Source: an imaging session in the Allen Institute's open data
# The same grating excites or suppresses inhibitory cells in visual cortex, depending on whether the mouse runs or rests

Running is usually said to turn up the volume in mouse visual cortex. In this recording it changed the sign of the response. While the mouse ran, a flashed grating excited four in five inhibitory neurons. When it rested, the same grating pushed three in five below their level just before the flash. Nearly half of the cells did both.

The session exposed this because the mouse, a novice at its task, gave up after 37 minutes and spent the remaining time alternating between sprints and rests in front of an unchanged display. Giving up made almost no difference to the cells' visual responses. Stopping made a great deal. Two minorities broke from the crowd: a superficial group that slowly woke during late rests, and a handful of deep cells that answered the grating strongly in either state.

## The circuit and the experiment

Inhibitory neurons regulate how strongly, and for how long, the cortex answers its input. Other work divides them into families. Parvalbumin cells inhibit the cell bodies of excitatory neurons, and somatostatin cells inhibit their dendrites. VIP cells mainly inhibit other inhibitory cells, and neurogliaform cells spread a slow inhibition through the upper layers. Here one female mouse, nearly four months old, carried the calcium indicator jGCaMP8s in inhibitory neurons of all families. No cell's family is known, so every such assignment below is a guess.

The recording followed 417 cells in primary visual cortex, at eight depths from 42 to 328 µm, about 11 times a second. That spans layer 1 to roughly the bottom of layer 2/3. Activity is given as a percentage of each cell's average fluorescence. Many of these cells probably fire continuously, so a change of a few percent means a shift in ongoing firing.

For an hour a grating appeared for 250 ms every 750 ms. On 288 of the 4,800 flashes it turned by a right angle. A prompt lick then earned water, except on 18 changes when water came free. This is an early stage of training, and the mouse was only partly competent. In the first 37 minutes it caught 61 of 154 changes (40%), while licking after 10% of comparable repeats (and on 5 of the task's 17 sham changes). After that it caught none of 116, though it still licked for free water. It ran for 79% of the hour, at a median of 37 cm/s.

## Rest reverses the response to a flash

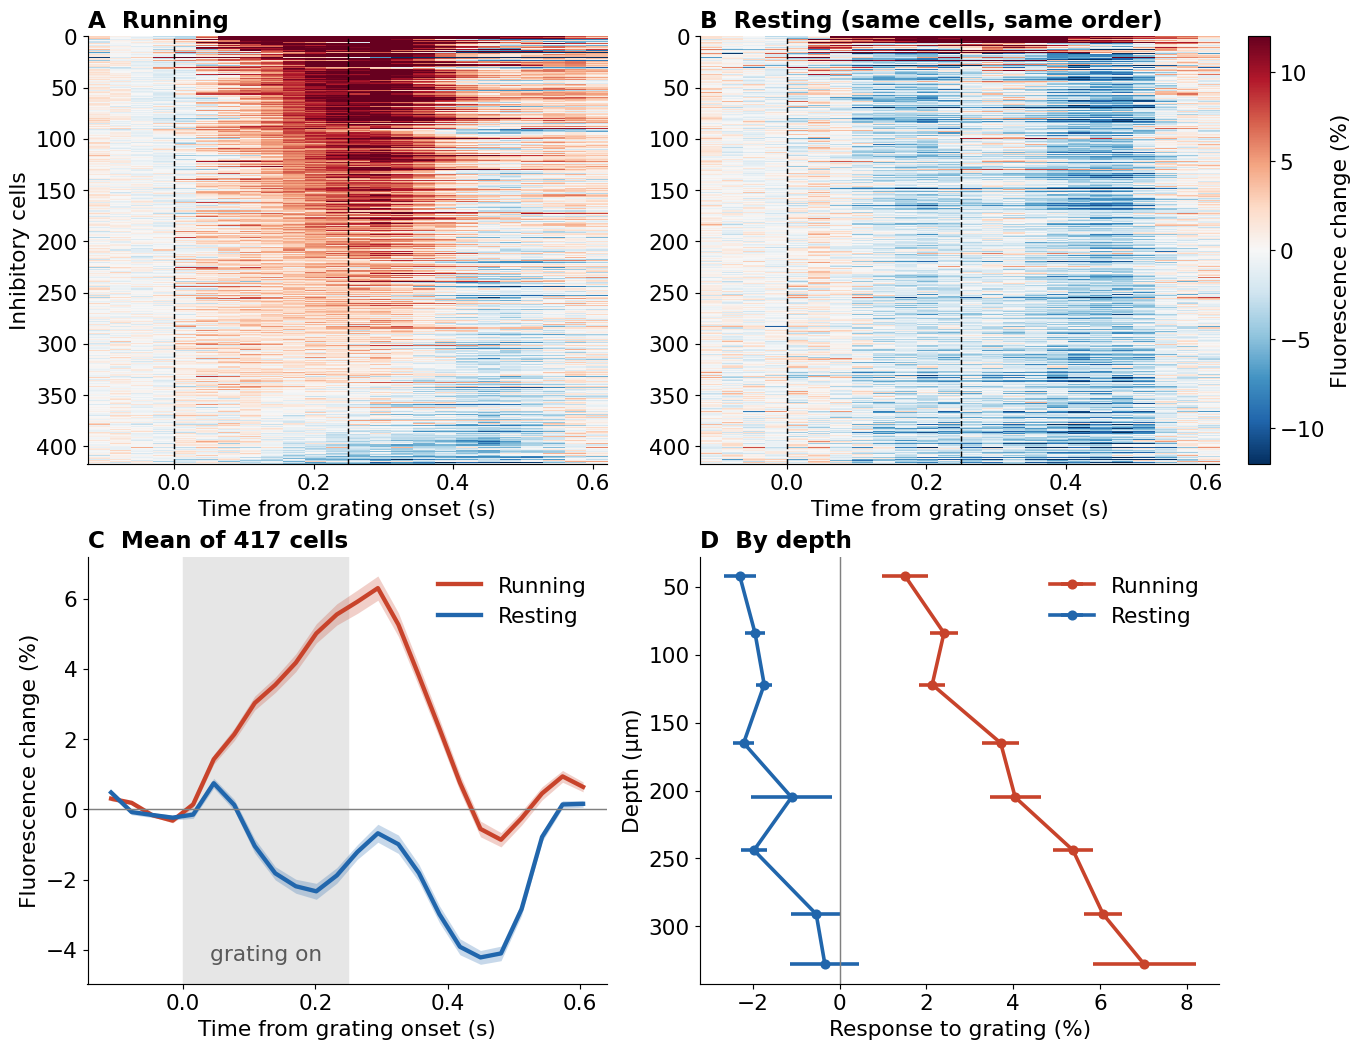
During running, a repeated grating excited 343 cells (82%) and suppressed 41. Activity climbed throughout the flash and peaked at about 0.3 s. Measured 0.1 to 0.3 s after onset, against the moment before the flash, the mean response was +4.1%. It grew with depth, from +1.5% in the top plane to +7.0% in the bottom one.

During 22 rests, the same gratings suppressed 249 cells (60%) and excited only 25, for a mean of −1.5%. The six rests without net suppression all stayed at or below +1%. In all, 191 cells (46%) switched from significant excitation to significant suppression. None switched the other way. The cells were also dimmer overall at rest: 346 were more active during running, by a median of 34% of their resting level.

The time course shows what changed (panel C). In both states the cells began to rise within about 50 ms. In the running mouse the rise continued. In the resting mouse it collapsed into a trough at about 0.2 s. A second small rise followed the end of the grating, and then a deeper trough at 0.45 s. At rest, then, each edge of the stimulus drew a brief answer followed by a longer lull.

The resting cells rebounded sharply from the second lull, so each flash arrived near the top of their cycle. Their suppression is a fall from that rebound, and the flashes never paused to reveal a true baseline. Measured against the whole gap between flashes, the response was +3.4% during running and about zero at rest, and a quarter of the cells still reversed.

The reversal deepened with time. In the first second of a stop the response was still about +1%. After more than 16 s of stillness it was −2.5%. On 32 flashes when the mouse stood still but licked, it was +0.9%. This suggests that the suppression needs falling arousal as well as still legs, although the pupil was not available to confirm it.

Most rests came late, but the passage of time does not explain the effect, because flashes during late running still gave +4.1%. Nor is it created by correcting for the glow of surrounding axons and dendrites, which itself reversed. Without that correction 282 cells reversed, and with an exaggerated correction 146 did.

Electrical recordings by others show that visual cortex responds transiently and with oscillations in stationary mice, and in a more sustained way in running mice (Horrocks and colleagues, 2024). Running is also known to raise the activity of parvalbumin, somatostatin and VIP cells alike during visual stimulation (Pakan and colleagues, 2016). The likely mechanism here is that the resting network briefly shuts down after each volley of input, and most inhibitory cells lose their excitatory drive along with everything else. In the aroused network that drive persists.

## The resting circuit still sees the grating

Eleven cells stood far outside the general suppression. They responded by an average of 17% at rest and 20% during running. Ten of them lay in the two deepest planes. A plausible guess is that they receive strong feedforward input, from layer 4 or the thalamus, and depend less on the surrounding network.

The population also kept information about the stimulus. During running, 192 cells (46%) preferred one grating axis to the other. Together the cells identified the axis on essentially every held-out flash. They even told a grating from its half-turn rotation, which presumably just shifts the stripes, on about 98% of flashes.

The pattern that marked each axis during running still identified it on 96% of resting flashes, so the mouse had not simply shut its eyes. Much of that surviving information lay in activity carried over between flashes. Judged by the flash-by-flash increment alone, accuracy fell from 93% during running to 69% at rest. The cells tended to keep their preferred axis, but the difference between the two axes shrank to about a third of its running size. Rest thus weakened the cells' preferences without erasing them.

## A superficial group wakes slowly during late rests

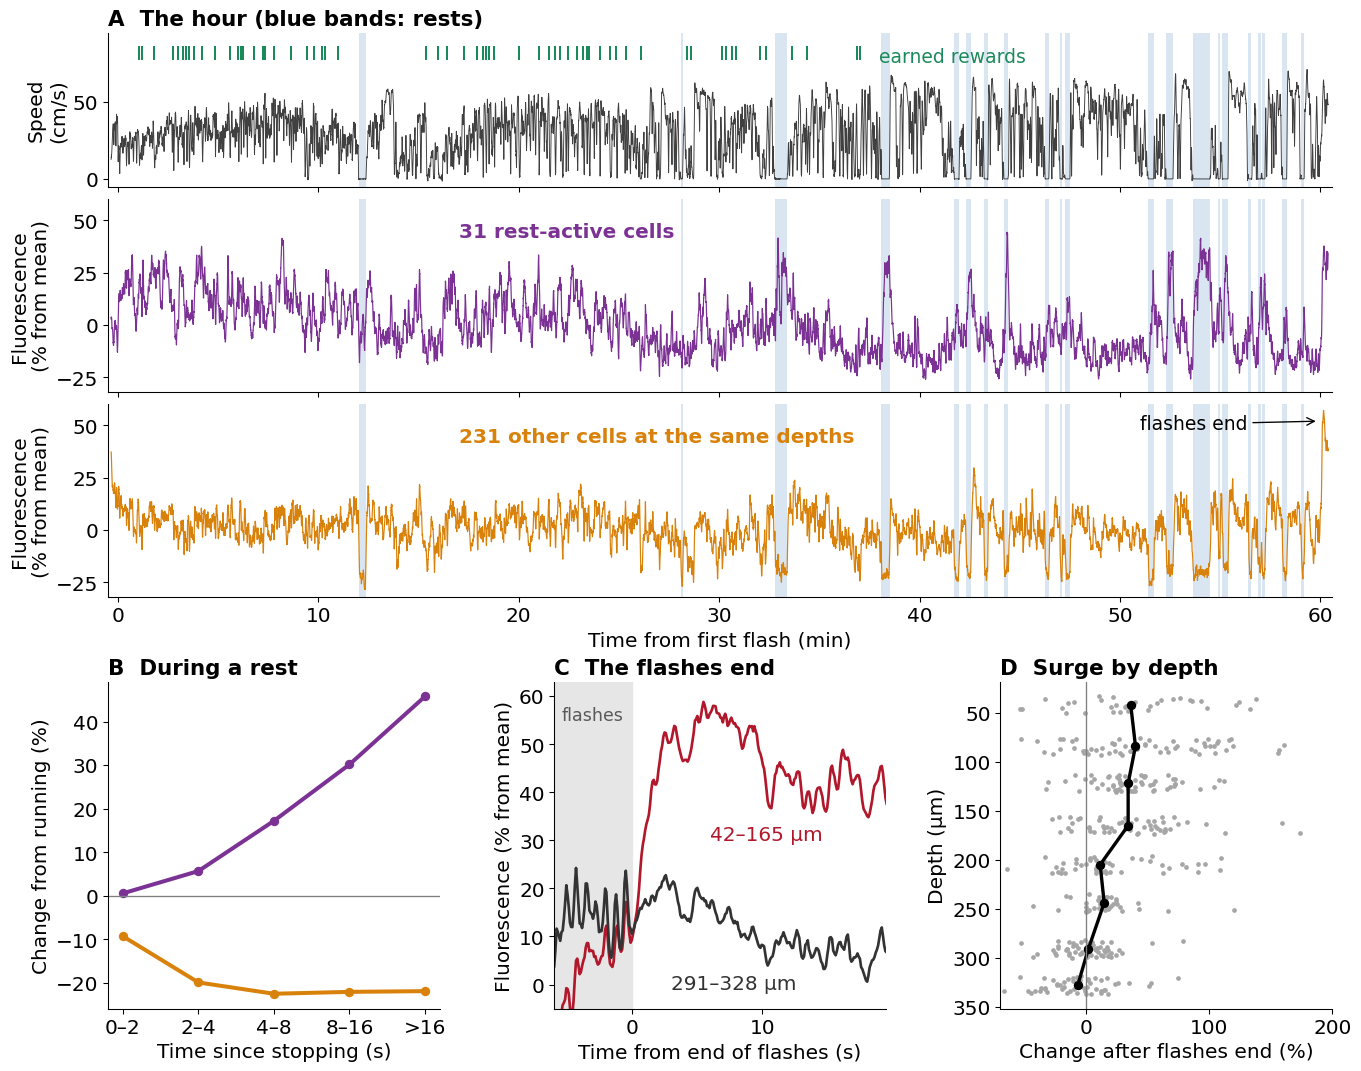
Only 36 cells were more active at rest than during nearby running. Thirty-one of them lay at 205 µm or above. They were concentrated at 84 and 122 µm, where they made up about one inhibitory cell in five.

These 31 cells kept their own clock (panel B). When the mouse stopped late in the session, their neighbours dimmed by about 20% within four seconds and stayed there. The group itself kept climbing. It was 6% above its late running level after 2 to 4 s, 30% above after 8 to 16 s, and 46% above in the few longer rests. Cells picked out on half of the rests all behaved the same way on the other half. The rests in which the group was most active were also those in which flashes most suppressed the other cells (rank correlation −0.56 over 22 rests). Stillness alone was not enough: in the three rests of the first half hour, two brief and one spent largely licking, the group dimmed by 10 to 15%.

The group already acted as a unit in the first 12 minutes, before the mouse had rested at all. Beyond what stimuli, running and licking explained, its members fluctuated together with a mean pairwise correlation of 0.31, against 0.14 for random cells at the same depths. Members more than 200 µm apart in different planes still correlated at 0.27. The shared swings had a time scale of about 6 s, compared with about 4 s in their neighbours and 1.5 s in the deep population.

Yet these were not simply cells of drowsiness. They rose when the task began and were highly active while the mouse ran and worked for water. At similar running speeds, they were 23% dimmer after the mouse gave up than in the first ten minutes. Their neighbours in the same planes dimmed by only about 5%. Late rests brought the group back, on average, to its early running level, so bleaching is an unlikely cause. But the cells did not track the task from moment to moment. Their level before a change did not predict a hit, and their swings over seconds did not follow the lick rate (correlation −0.06).

Most superficial inhibitory types are known to prefer running, but certain neurogliaform and VIP subtypes prefer rest, as do parvalbumin basket cells (Bugeon and colleagues, 2022). Given its depth and slowness, my guess is that this group is one of the neurogliaform or VIP subtypes, following a shared neuromodulatory input. It might help to impose the resting suppression, or it might only reflect the same state.

## The upper layers surge when the flashes end

The largest sustained event of the session came when the stimulus stopped (panels C and D above). The superficial cells surged, reaching half their rise about one second after the next flash was due. They stayed high for the 20 s that remained. For 189 cells (45%), a 17-second stretch of this period was the most active of the whole recording. No other stretch held that record for more than about 20 cells.

The mouse sped up at that moment, but speed does not account for the surge. Compared with late running at the same speed, about 51 cm/s, cells at 165 µm and above were a median of 36% brighter. Cells in the two deepest planes were unchanged (−1%), and 80 cells fell by more than 10%. The less a cell had been excited by the flashes, the more it gained when they ended (rank correlation −0.51).

The mere absence of gratings seems to explain little of this. Just before the task, when the screen was presumably the same blank grey, the superficial cells were only 6% above their early task level.

VIP cells are known to be suppressed by high-contrast gratings (Millman and colleagues, 2020), and to ramp up when an expected image is omitted (Garrett and colleagues, 2020). The surge may be an extended version of that ramp, as superficial cells escape an hour of stimulus-driven inhibition. Surprise is an equally good explanation, since the mouse also began to lick, and the same cells were briefly high when imaging began. The event happened once and cannot decide between the two.

## Before a lick, the circuit reports braking

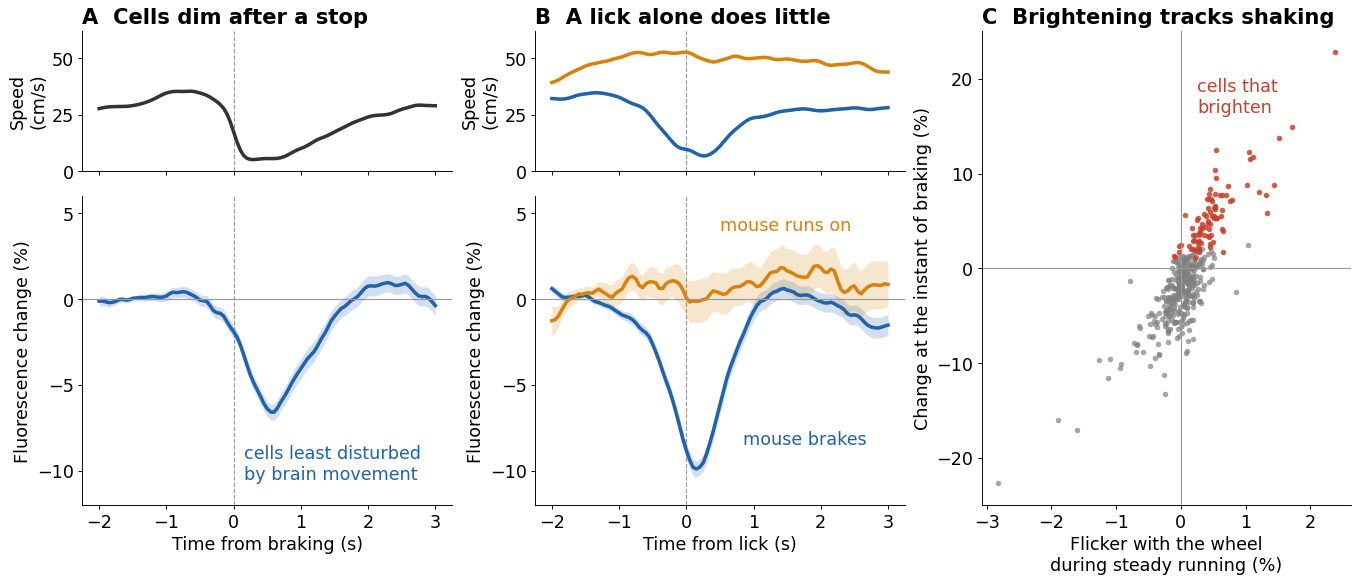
Apart from its long rests, the mouse made many abrupt stops, most lasting a second or two. Across 139 stops unrelated to changes or rewards, 276 cells (66%) dimmed. In the third of cells least disturbed by brain movement, the dip reached about −7% some 0.6 s after the sharpest deceleration (panel A).

Braking accounts for what looked like preparation to lick (panel B). The mouse slowed before 94% of 197 isolated, unrewarded licks, and the majority's dip was half complete 0.25 s before the tongue touched the spout. But the dip followed the wheel closely, about 0.1 s behind it. It averaged −7.7% when the mouse lost more than half its speed, and −0.2% on the 21 licks when it barely slowed.

Reward brought a similar dip as the mouse stopped to drink. In the second or so after a rewarded lick, 339 cells fell and only 14 rose. Others have found that reward activates most VIP cells across the cortex (Szadai and colleagues, 2022). No such broad activation appeared here, though the loss of running drive could have masked it. Most of these cells probably lose a movement-related input whenever the mouse stops, whatever its reason for stopping.

About one cell in five, mostly in the deeper planes, instead brightened by some 7% at the instant of braking. This is almost certainly the brain shifting through the focal plane rather than firing. During steady running, cells flickered in step with jolts of the wheel five to eight times a second, some brightening as others dimmed. That flicker predicted each cell's change at braking (correlation 0.83, panel C), and allowing for it removed over 90% of the pulse. The reversal at rest and the response to a new orientation both remained in the cells that barely flickered.

## The cells report changes that the mouse ignores

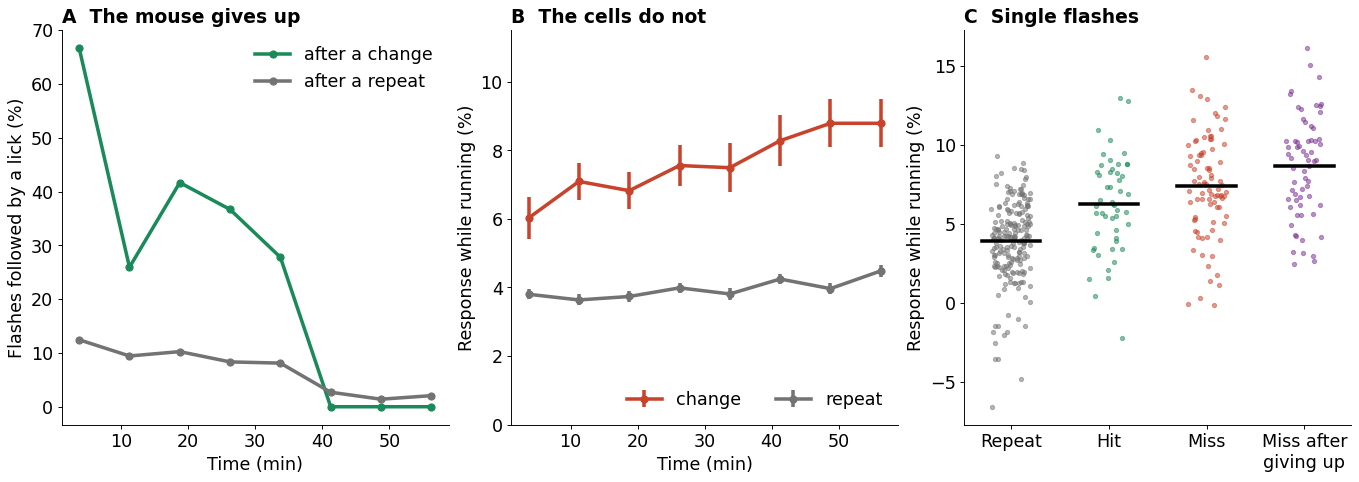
A new orientation nearly doubled the response during running, to 7.5% from 3.9% for a well-repeated grating. The enhancement was significant in 277 cells (66%), while 27 responded less. It left a tail. Activity between flashes stayed almost 5% higher for the next two flashes and had largely subsided by the fifth, about four seconds later. The first repeat added only 2.2% on top of this raised level. Neither a reward on the previous change nor the number of preceding repeats had a reliable effect.

A larger change response did not bring success. It was 6.2% on hits, 7.4% on misses while the mouse was still working, and 8.6% after it gave up. That backward ordering partly reflects running speed. Allowing for speed left no reliable difference between hits and misses, and at matched speeds the response was 7.1% before giving up and 7.5% after.

The pattern across cells was even more dependable than its mean. A pattern taken from the period after the mouse gave up ranked an earlier change above a repeat 99% of the time, equally for hits and misses. Even at rest, where 29 changes produced no net rise, it did so 86% of the time.

The mouse's biases were absent from this signal. While working, it caught 40 of 77 changes to one axis but only 21 of 77 to the other, yet the cells responded equally to both (7.0% and 6.9%). Some misses were probably just slow: 27 of 93 were followed by a lick up to 0.75 s past the deadline, about three times the chance rate.

The probable mechanism is adaptation. Inputs tuned to the repeated grating weaken, and a new orientation recruits fresh ones, which inhibitory cells pool. That requires no interest in the task. In this novice the evidence for a change was present in visual cortex on nearly every running trial, so the failures most likely arose in turning it into a timely lick.

## What one session can show

This is one hour in one mouse, with no excitatory cells recorded and no view of the eye. Running, arousal and eye movements cannot be fully separated, and no mechanism above was tested by intervention. Over the hour the top planes dimmed and the deep planes brightened, by up to about a quarter. The surrounding tissue drifted in the same direction, so that trend may be optical.

What the session does show is that a label such as "excited by gratings" described nearly half of these inhibitory cells in only one behavioural state. Whether the animal was running mattered far more to them than whether it was doing the task.

